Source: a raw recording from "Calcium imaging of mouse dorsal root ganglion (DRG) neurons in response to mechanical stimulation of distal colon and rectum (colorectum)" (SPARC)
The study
The authors stimulate the mouse colorectum mechanically and chemically and record from DRG still connected to it ex vivo, to characterize its sensory neurons and map where they lie across thoracolumbar and lumbosacral ganglia.

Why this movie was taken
It is one of many recordings made to survey whole ganglia at different spinal levels. This is an L2 DRG from a female, 29.7 weeks old, saline group. VGLUT2 sensory neurons express GCaMP6f, which brightens when calcium rises. The stimulus, judged only from the file name, is probably graded distension (steps from 15 to 60 mmHg); onset times are not recorded. Only a small share of the neurons serve the colon. Top panel: widefield fluorescence, reduced in size. Bottom panel: the same field, aligned, showing local rise over baseline relative to surroundings (black none, white 4%), lightly smoothed in space and time; it hides field-wide changes, and focus shifts, movement or drifting debris can light it up. Rings or crescents there are probably dust. The 175 frames, one in 12 of 2100, are listed as 0 to 34.8 s, so brief events can be missed. The recorded frame rate and pixel size do not fit this file; scale is unknown.

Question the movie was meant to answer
Do any cells in this ganglion change their calcium signal during the recording, and if so where, when and for how long?

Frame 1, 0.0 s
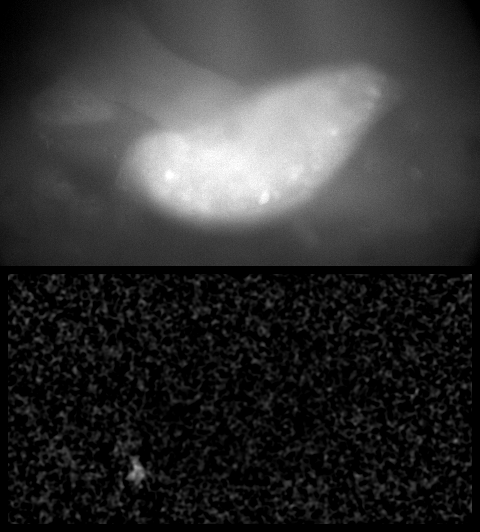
This is an L2 dorsal root ganglion, a packed cluster of sensory neuron cell bodies, still connected to the colorectum. Each neuron sends one axon branch to peripheral tissue and another to the spinal cord. In colonic afferents, wall stretch opens mechanically sensitive channels in the endings. Spikes then travel toward the cord and can invade the soma, where voltage-gated channels admit calcium and GCaMP6f brightens. The recording probably tests which of the few colon-serving neurons here respond as distension steps up, though the stimulus is inferred from the file name.

At the start, the ganglion looks mostly quiet. VGLUT2 neurons give it a bright, bean-shaped glow, blurred because widefield light from many layers of somata overlaps. A few compact spots, probably single somata, stand out near its margins, but they show no matching local rise. Their brightness therefore probably reflects strong GCaMP expression or steadily high calcium, or autofluorescence, rather than a response now.

The one clear rise is an irregular patch at or just beyond the ganglion's blurred rim, near its blunter end. It could be an edge neuron or fibre already active, but its position and ragged shape fit tissue movement or debris at least as well; how it changes over time should help decide.

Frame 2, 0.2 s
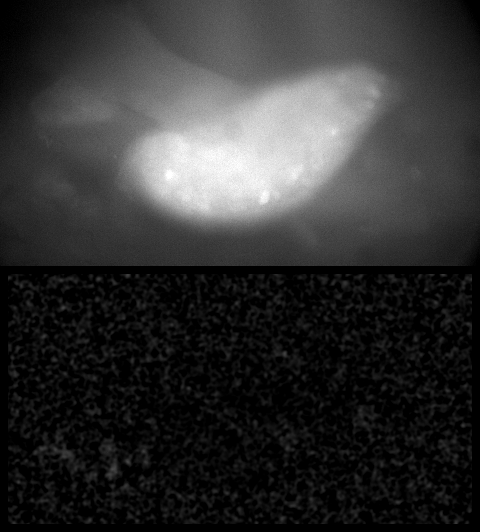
No neuron within the ganglion shows a convincing calcium rise over this interval. The patch at the blunt-end rim has all but disappeared, and faint, ragged smudges now lie mostly in the surrounding tissue beyond that end. An active soma should brighten and dim in place, keeping a compact outline, because its calcium is pumped out or buffered within a fixed cell body. A signal that breaks up and reappears elsewhere, where few or no somata are expected, instead fits drifting debris or slight movement of loose tissue. This weakens the earlier idea of an active edge neuron or fibre, though a brief transient ending there cannot be excluded, especially since the time scale is uncertain.

The compact bright spots, probably somata, keep their brightness without a clear local rise, so they still look like steady emitters. If distension has begun, it has not yet recruited a detectable neuron here.

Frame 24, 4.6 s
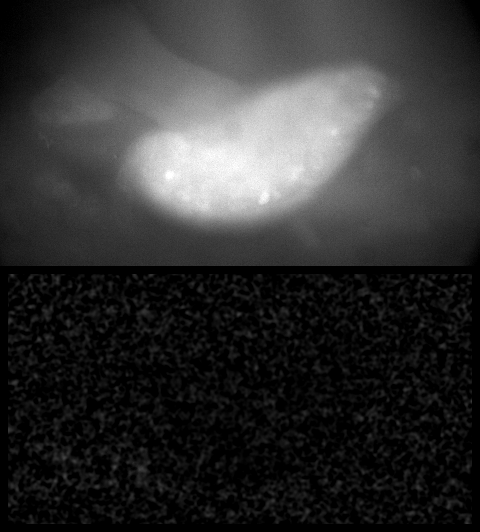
The ganglion's neurons remain quiet: no soma shows a compact local rise that holds its place, and the bright marginal spots, probably somata, stay steady. The ganglion itself also holds its position, so nothing yet suggests that the colon has been loaded. If it has, then any colon-serving neurons in view either lie below threshold or fire too little to raise somatic calcium detectably.

The only activity lies at and just outside the blunt-end rim. There, fragments flanking a dark gap alternate several times with a single patch that fills the gap; the patch is clearest near 3.0 and 4.4 s and is fading by 4.6 s. A neuron would not trade signal with its surroundings this way, since its calcium rises and clears inside one fixed cell body. The swap instead fits loose tissue or an attached strand shifting back and forth, perhaps pushed by bath flow or tugged through the connected nerve. This favours movement over the one-way drift of debris suggested earlier, because signal returns to the same few places. A fainter smudge farther out in the surrounding tissue also comes and goes without taking a cell-like outline.

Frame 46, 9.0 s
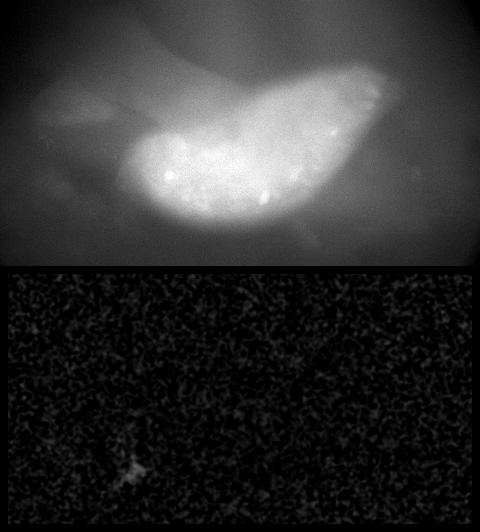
The colon is probably distended for the first time in this interval. At about 6.6 s the whole ganglion shifts abruptly toward its convex side, by well under a thousandth of its length, and stays displaced through 9.0 s. A sudden, held shift like this is what a pressure step pulling on the connected nerve could cause. No neuron answers it with a convincing calcium response, so any colon-serving cells in focus probably lie below threshold.

The loose tissue outside the blunt-end rim swaps again between fragments and a single patch. At the shift the fragments return and last about two seconds, far longer than before, until the patch reforms by 8.8 s. The same pull probably displaces this tissue too.

A faint, diffuse rise lies near the bright, probable somata along the convex margin from about 6.6 to 8.6 s, the same period as the fragments. A weakly firing neuron below the surface could look blurred like this. However, it has no cell-like outline, and the somata beside it do not change, as they should if the whole ganglion had tilted or lost focus. Out-of-focus material moving together with the rim tissue is more likely.

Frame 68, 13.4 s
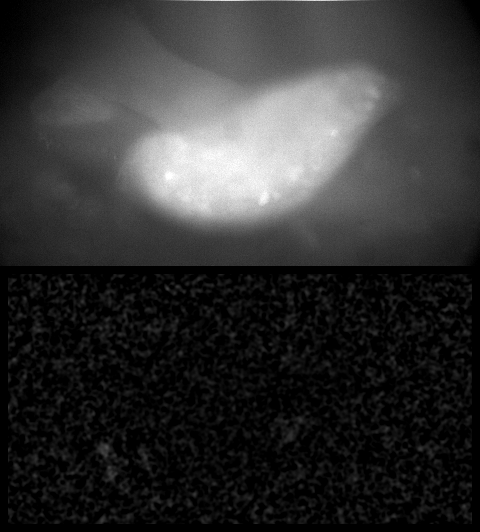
The ganglion's neurons still show no convincing calcium response, although the colon is probably released and then distended again. The ganglion moves back toward its starting place at about 11.6 s and is displaced once more at 13.0 s, by nearly twice as much as the first time. The first displacement lasted about five seconds, the length of each pressure step in earlier recordings from this kind of preparation [PMC6513768]. The movement therefore probably marks the stimulus, with a pause of about 1.5 s between steps.

The faint, diffuse rise near the probable somata along the convex margin returns at about 10.2 s and again by 13.4 s. Both times it appears while fragments flank the dark gap at the blunt-end rim, and it is absent or indistinct when the single patch fills that gap. This coupling weakens the case for a neuron, because a firing soma would have no reason to follow loose tissue some distance away. Out-of-focus material moving with that tissue would link them.

The rim tissue also swaps states between the presumed steps, so something else, such as bath flow, must move it too. The bright marginal somata stay steady.

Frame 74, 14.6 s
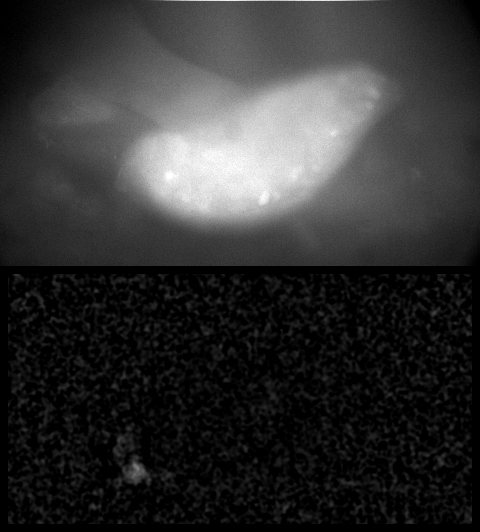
The ganglion's neurons still show no convincing response, and the diffuse rise near the probable somata along the convex margin again follows the moving tissue. It is clearest at 13.6 to 13.8 s, when the fragments outside the blunt-end rim are brightest, weakens with them at 14.0 s, and is gone as they almost vanish at 14.2 s. The single patch then fills the gap by 14.4 s and persists at 14.6 s. Two sites rising and fading together fit one mechanical disturbance better than a neuron, whose calcium usually rises quickly and then declines more slowly as it is buffered and pumped out.

The near-blank moment also makes sense for rocking tissue: it probably passes through its average position, where it matches the baseline, before swinging to the other side. A small, deep calcium response could still be hidden beneath this motion, but nothing here requires one.

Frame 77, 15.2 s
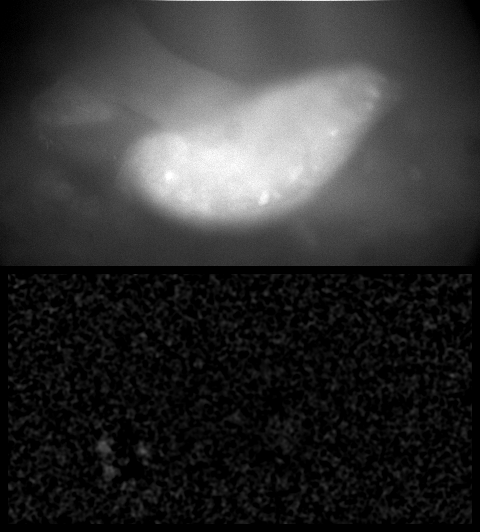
The ganglion's neurons remain without a convincing calcium response, and the loose tissue outside the blunt-end rim makes another swing. Its single patch holds its place through 14.8 s, has halved by 15.0 s, and by 15.2 s has given way to fragments around a dark gap where the patch had been. The tissue thus seems to dwell on one side, then cross quickly through its average position. The ganglion itself stays at its displaced position, so the presumed distension is still held and this swing needs another driver, perhaps bath flow.

A very faint, broad rise returns near the probable somata along the convex margin at 15.2 s, again together with the fragments. Its reappearance with this phase supports moving, out-of-focus material over firing by a deep neuron, although it is barely above the background flicker. The bright marginal somata stay steady, so nothing here indicates that distension has recruited a colon-serving neuron.

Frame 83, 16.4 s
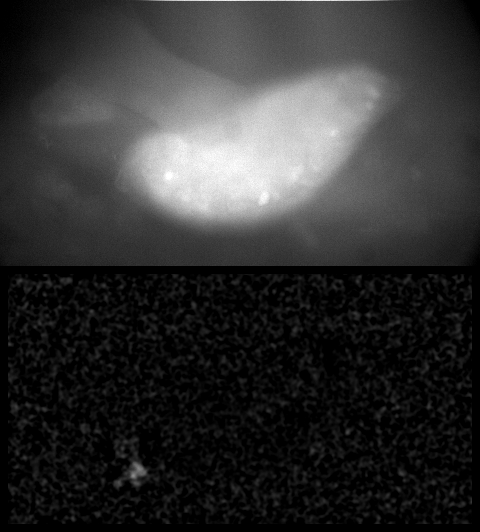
The ganglion's neurons again show no convincing calcium response, while the loose tissue outside the blunt-end rim completes another half-swing. Its fragments are strongest at 15.4 s, fade through 15.8 s and nearly vanish at 16.0 s, before the single patch fills the gap at 16.2 s and strengthens by 16.4 s. The fragments peak roughly 1.7 s after their previous peak, but the interval before that was about twice as long. The motion is therefore irregular, and fits uneven bath flow or tugging better than a steady pump rhythm.

The diffuse rise near the probable somata along the convex margin follows the same course, clearest at 15.4 to 15.6 s and largely gone by 16.2 s. The marginal somata keep their brightness and sharpness throughout, so the ganglion is not going in and out of focus; out-of-focus material moving with the rim tissue explains the glow better. The ganglion also keeps its displaced position, as if the same distension step were still held. A weak response could still hide beneath the moving material.

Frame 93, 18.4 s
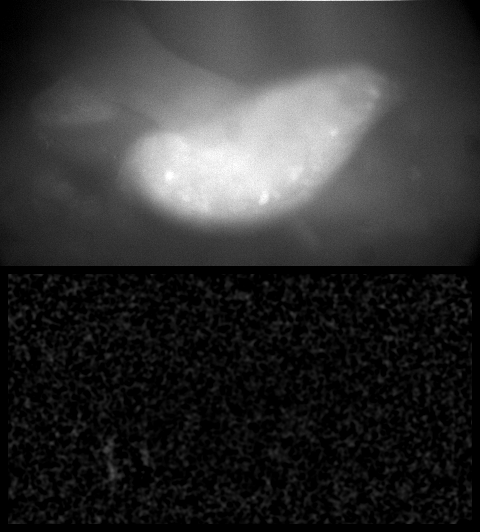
The colon is probably released again, and no neuron has convincingly answered the second step. At about 18.0 s the ganglion returns toward its earlier position, five seconds after it was displaced, as at the end of the first presumed step. At 18.2 to 18.4 s a faint, smudged rise of less than 1% lies beside the brightest convex-margin soma, too weak and formless to call a response.

The loose tissue outside the blunt-end rim keeps its single patch, dimming a little at 17.4 s and recovering by 17.8 s, until the ganglion moves. The patch then falls quickly, with fragments by 18.4 s. The tissue thus feels the same pull as the ganglion, in addition to its irregular swings.

A smooth dark zone shifts from the concave toward the convex side of the ganglion's narrower half between 16.4 and 17.0 s, then fades by 17.4 s. Falling calcium would stay within fixed somata, so a passing out-of-focus shadow is more likely, and the faint rise beside it need not be firing.

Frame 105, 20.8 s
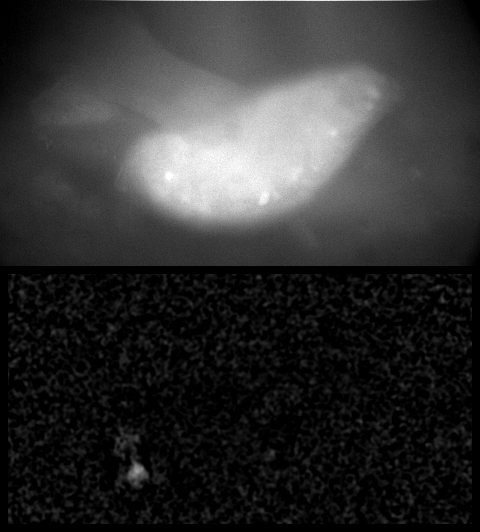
One neuron along the convex margin may now be showing the first calcium response, just as a third distension step probably begins. The ganglion is displaced again at about 19.5 s, 1.5 s after the last release and farther than before. A small, compact rise beside the brightest probable soma there is faint by 19.6 s, most distinct at 20.2 to 20.4 s at a little over 1%, and weaker by 20.8 s. It holds its place and peaks after the fragments outside the blunt-end rim have begun to fade, as expected if spikes briefly admitted calcium into one soma. A shift of the ganglion this small could change the spot by only about a fifth of that. Moving material over the cell could still contribute, and temporal smoothing could prolong the spot, so a repeat would help decide.

The broader rise farther along that margin still follows the fragments, strongest at 20.0 s with a dark zone on its inner side. That bright-dark pairing fits out-of-focus material displaced sideways. The rim tissue then swings back, its single patch strong at 20.8 s.

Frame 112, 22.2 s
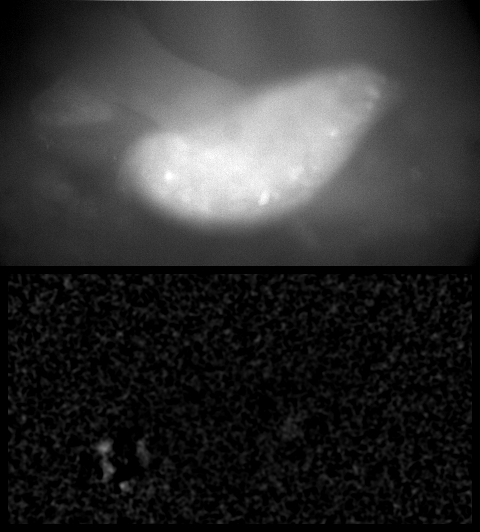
The candidate neuron beside the brightest convex-margin soma does not sustain its full rise: by 21.0 s the spot sinks into background flicker, at roughly half its peak on average. The ganglion stays at its displaced position meanwhile, so the fall does not come from the ganglion moving back. Calcium leaving a briefly active soma would fade like this, since GCaMP6f in DRG somata usually returns to baseline within 1 to 2 s [PMC6513768]. The rise is still weak enough that material moving over the cell could contribute.

The loose tissue gives a useful pause here. Its single patch collapses by 21.2 s, and only faint traces remain until 22.0 s, so it probably rests near its average position. In this calmer window no soma shows a clear compact rise, so motion is unlikely to be hiding a strong, sustained response even though the presumed distension is held.

At 22.2 s the fragments return abruptly around the dark gap, and the broad rise farther along the convex margin returns with them. This renewed pairing again favours out-of-focus moving material over firing there.

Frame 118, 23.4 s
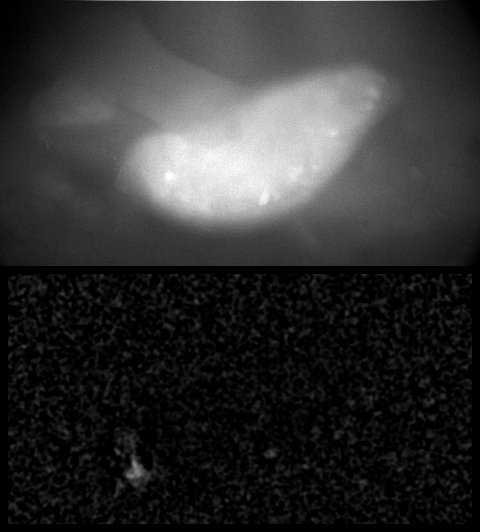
The candidate neuron beside the brightest convex-margin soma is active again while the presumed third distension step is still held. A small, compact rise emerges at the same place by 22.8 s and persists to 23.4 s at a little over 1%. Over that time the tissue outside the blunt-end rim swings from fragments to its single patch, and the broad rise farther along the margin disappears. Material shifted sideways should reverse its signal on the opposite swing, so persistence favours brief firing that admits calcium into one cell body. The ganglion as a whole barely moves, so it cannot carry a soma far enough to make this spot.

The case is still not settled. Both appearances begin in the fragment phase, and the rise is weak, although the repeat at one fixed site makes chance flicker unlikely. If it ends when the colon is released, distension becomes a likelier cause.

The broad rise, strongest at 22.4 to 22.6 s with a dark zone on its inner side, again follows the fragments and fits displacement of out-of-focus material.

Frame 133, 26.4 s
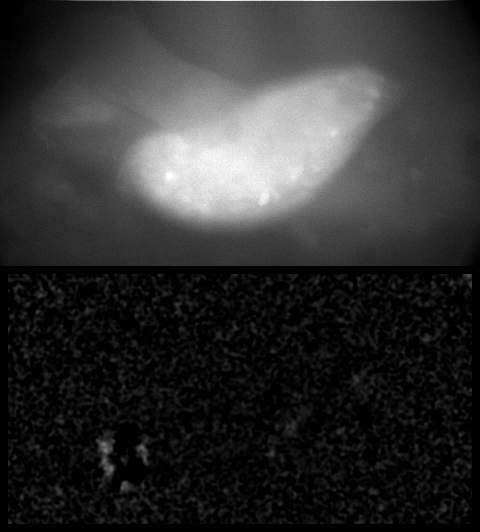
The candidate neuron beside the brightest soma dims just as the colon is probably released. Its spot persists to about 24.2 s and weakens by 24.4 s, as the ganglion moves back at about 24.5 s to end the third presumed step; the remaining rise is gone by 25.8 s. The ganglion is displaced again at 26.0 s, and the spot is faintly back at 26.4 s. Spikes driven by wall stretch would stop and restart this way, although the changes are only about 1%.

A second neuron becomes a candidate at the same release. A compact rise of about 1.5 to 2% appears near the convex margin in the ganglion's narrower half, clear from 24.4 to 25.6 s and gone by 25.8 s. So small a shift of the ganglion cannot produce it, and the earlier releases lit nothing there, so a short burst as pressure falls is possible. A broader glow covers about the same site at 26.2 to 26.4 s as fragments return outside the blunt-end rim, so moving material may add to it.

A faint, broad mid-ganglion rise beside a dark zone accompanies the rim tissue's single patch at 24.0 to 24.4 s. Its dark side faces the convex margin, the reverse of the fragment phase, as if the same out-of-focus material had shifted the other way.

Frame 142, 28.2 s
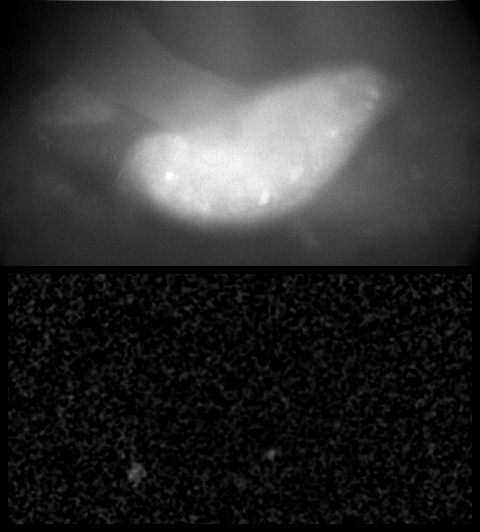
The candidate neuron beside the brightest convex-margin soma raises its calcium further while a fourth presumed distension step is held. Its compact spot grows from about 1% at 27.0 s to nearly 2% by 27.4 to 27.6 s, and is still about 1.6% above its surroundings at 28.2 s, when the broad rise farther along the margin has gone. Its activity at one fixed spot in successive steps, separate from that broad rise, fits firing that admits calcium into a single cell body.

The timing against the loose tissue still calls for some caution. As before, the spot builds during the fragment phase and survives into the swing, here as the rim tissue's single patch begins to form. However, the ganglion keeps its position and the marginal somata show no consistent change in sharpness, so a soma carried through focus is an unlikely source. The recurrence makes the site real and now leans toward a neuron.

The second candidate, in the narrower half, gains no support: the broader glow there fades by 26.8 s without a compact spot.

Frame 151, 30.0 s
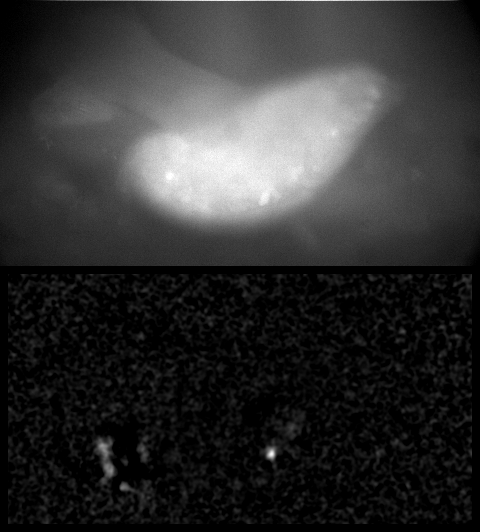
One neuron along the convex margin now shows the first convincing calcium response of the recording. The spot beside the brightest soma strengthens from about 28.4 s, stays in one compact place and climbs from roughly 2% to more than 4.5% above its surroundings by 30.0 s. Meanwhile the tissue outside the blunt-end rim goes from its single patch at 28.4 s to nearly nothing at 28.8 to 29.0 s, back to the patch by 29.4 s, then to fragments at 30.0 s. The spot follows none of these swings, and the rise is far too large for the slight displacement of the ganglion.

The gradual build-up suggests repeated spikes invading the soma, each admitting calcium faster than buffers and pumps remove it. The ganglion is still displaced as it has been since 26.0 s, so distension is probably being held and is a likely driver. The cell's weak activity in the third step and its absence in the first two would fit a high threshold, if pressure rises from step to step. The slow climb would then reflect increasing or summing discharge, although spontaneous firing is not excluded.

The broad rise farther along the margin still returns with the fragments, and no other soma clearly joins in.

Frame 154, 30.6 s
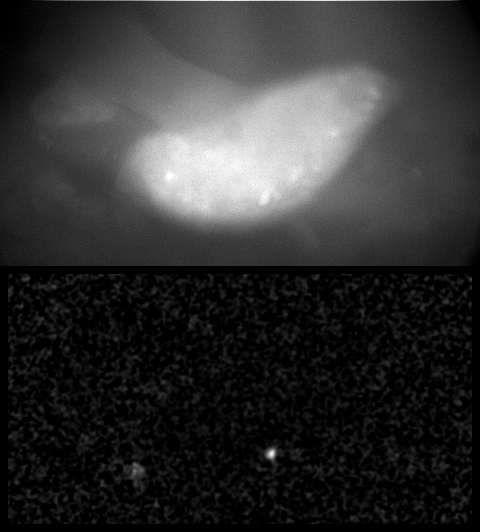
The responding neuron beside the brightest convex-margin soma keeps its calcium raised while the presumed distension is still held, which strengthens the case for a real response. Its compact spot barely changes in place or brightness from 30.0 to 30.6 s, while the tissue outside the blunt-end rim goes from fragments (30.0 to 30.2 s) to almost nothing (30.4 s) and then to a forming single patch (30.6 s). The near-blank moment is the best test: the tissue is then probably close to its average position, so displacement should add little, yet the soma stays bright.

A plateau like this could mean that continuing spikes bring calcium in about as fast as buffers and pumps remove it. Slow clearance, GCaMP6f's own decay and temporal smoothing could also hold the signal up after firing stops, so these frames cannot show whether the cell is still spiking.

The broad rise farther along the margin vanishes with the fragments by 30.4 s, again fitting moving out-of-focus material. No second soma clearly joins in, so distension is visibly recruiting one cell at most at this moment.

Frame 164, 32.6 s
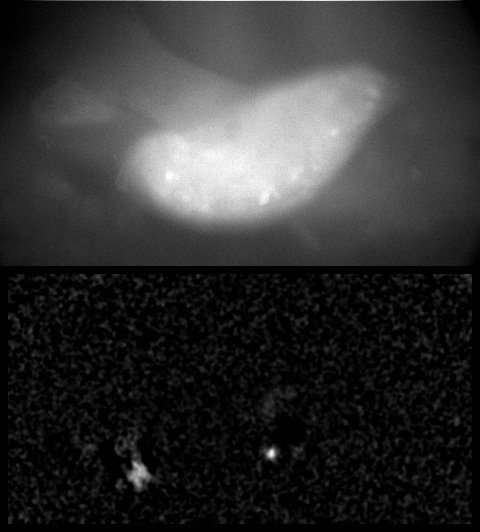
The responding neuron beside the brightest convex-margin soma stays active-looking after the colon is probably released. The ganglion moves back at about 31.0 s, five seconds after the last displacement, yet the soma's calcium holds about 5% above its surroundings through 32.6 s. Its compact spot keeps its place while the tissue outside the blunt-end rim builds to a strong patch (31.2 s), fades, shows faint fragments (32.0 s) and returns as a strong patch (32.6 s). This independence further favours calcium in one soma. Firing may continue after the stretch ends, but 1.6 s is still within the usual recovery time of GCaMP6f in DRG somata [PMC6513768], so slow clearance remains possible.

Most of the other changes fit movement. A faint mid-ganglion glow beside a dark zone appears at 31.2 and 32.6 s, when the patch is strongest. The dark side faces the convex margin, the reverse of the fragment-phase pairing, as expected if the same out-of-focus material is displaced in opposite directions. A very faint second spot near the responder is hinted at 32.4 to 32.6 s, too weak to count.

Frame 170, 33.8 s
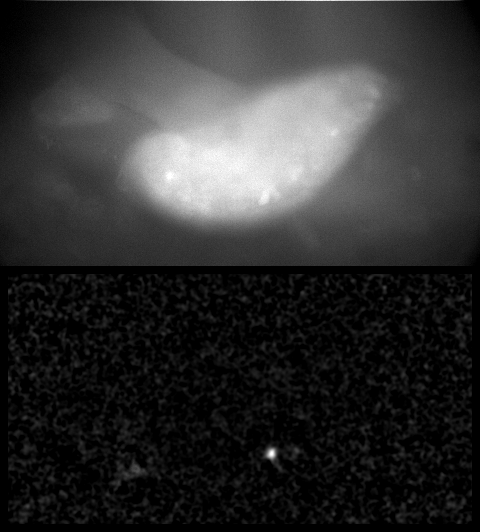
The responding neuron beside the brightest convex-margin soma keeps its calcium raised for more than a second longer, now nearly three seconds after the presumed release. Its spot holds place and brightness while the patch outside the blunt-end rim stays strong to about 33.2 s, then fades strongly by 33.8 s. The mid-ganglion glow and its dark zone weaken over the same time. With the tissue probably near its average position again, displacement cannot easily explain this one cell. GCaMP6f in DRG somata usually recovers within 1 to 2 s [PMC6513768], so a flat plateau this long suggests that the cell goes on firing without the stretch, although unusually slow clearance is not excluded.

A faint tail also leaves the spot by 33.4 s and remains at 33.8 s. It could be calcium in the cell's initial axon, but light along the edges of neighbouring somata could look the same. A weak second spot nearby, hinted at 32.6 s, is clearest around 33.4 to 33.6 s, at a little over 1%, and slightly dimmer by 33.8 s. It is compact and larger than the ganglion's movement could make, so it may be a neighbouring neuron, but it remains only a candidate.

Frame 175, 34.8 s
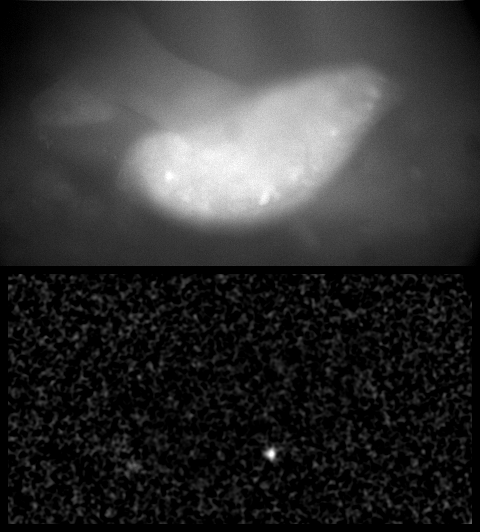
The responding neuron beside the brightest convex-margin soma still has raised calcium when the recording ends, about six seconds after its rise strengthened and nearly four after the presumed release. Its spot stays compact and in place, without decay, while the tissue patch outside the blunt-end rim strengthens to 34.6 s, with the mid-ganglion glow, and fades sharply by 34.8 s. Such persistence favours continued firing over slow clearance. Recovery is never seen, so these frames give only a minimum duration.

The faint tail is largely gone by 34.0 s although the soma stays bright, which weakens the idea of calcium in its initial axon. The second spot nearby remains visible from 34.0 to 34.6 s, while the patch strengthens, and is weaker in the noisier last frame. It does not follow the patch, so a second neuron is possible, but at little more than 1% it is not established.

Overall, one neuron responds convincingly, after weaker rises from about 19.6 s. The ganglion's four displacements probably mark four distension steps. The cell is silent in the first two, weakly active in the third and strongly active in the fourth, so distension is a likely cause, though no pressure record confirms it.

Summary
This L2 ganglion houses sensory neuron somata whose axons link peripheral tissue to the spinal cord. When colonic wall stretch excites an ending, spikes can invade the soma, open calcium channels and brighten GCaMP6f.

The whole ganglion is slightly displaced four times, at about 6.6–11.5, 13.0–18.0, 19.5–24.5 and 26.0–31.0 s. A companion recording of this ganglion shows the same rhythm, and other recordings named for distension show matching five-second periods of activity. Earlier work used five-second pressure steps [PMC6513768]. The displacements therefore probably mark the distensions, and the listed clock is roughly right.

The neurons stay quiet through the first two steps. One soma beside the brightest convex-margin soma rises by about 1% in the third, dims at release, then climbs to about 5% in the fourth and stays there to 34.8 s. Loose tissue outside the blunt-end rim swings irregularly, and broad glows within the ganglion follow it. The somata beside those glows do not change, so out-of-focus moving material explains them better than refocusing of the whole ganglion.

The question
Yes: one neuron on the convex margin, beside the brightest soma, changes its calcium convincingly from about 28.4 s to the end, more than six seconds. The ganglion's slight movement could account for only about 0.2%. Weaker rises at 19.6–20.8, 22.6–24.2 and 26.2–28.2 s at the same site are probably earlier activity of this cell. Two further candidates are a spot in the narrower half (about 24.4–25.6 s, at the third release) and a slow, weak rise near the responder (about 32.4 s to the end). Neither is established.

The movie therefore answers where and when, but not for how long, because recovery is unseen. Pressure at each step is not recorded, and weak, deep or brief responses may be missed.

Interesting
1. The responder may be a high-threshold colonic afferent: it is silent in two steps, weak in the third and strong in the fourth. It would be an unusual find, because tracing from mouse distal colon labelled neurons mainly at L6, with fewer at S1 and T13–L1, and did not list L2 [PMC11263295]. Confidence is moderate to low. Repeated steps in rising and random order, with pressure recorded and a colonic tracer, would test it.

2. Its calcium stays up for nearly four seconds after the presumed last release, although GCaMP6f in DRG somata usually recovers within 1–2 s [PMC6513768]. Firing may outlast the stretch, or clearance in this cell may be slow. Confidence is moderate. A longer recording, full-rate traces and spikes evoked from the dorsal root for comparison would separate these.

3. The steadily bright somata show no clear rise, while a dimmer neighbour responds. They may have high GCaMP expression, raised resting calcium, damage or autofluorescence. I am fairly sure of the contrast, not its cause. Brief high-potassium depolarization, calcium-independent excitation and a viability dye could distinguish these.

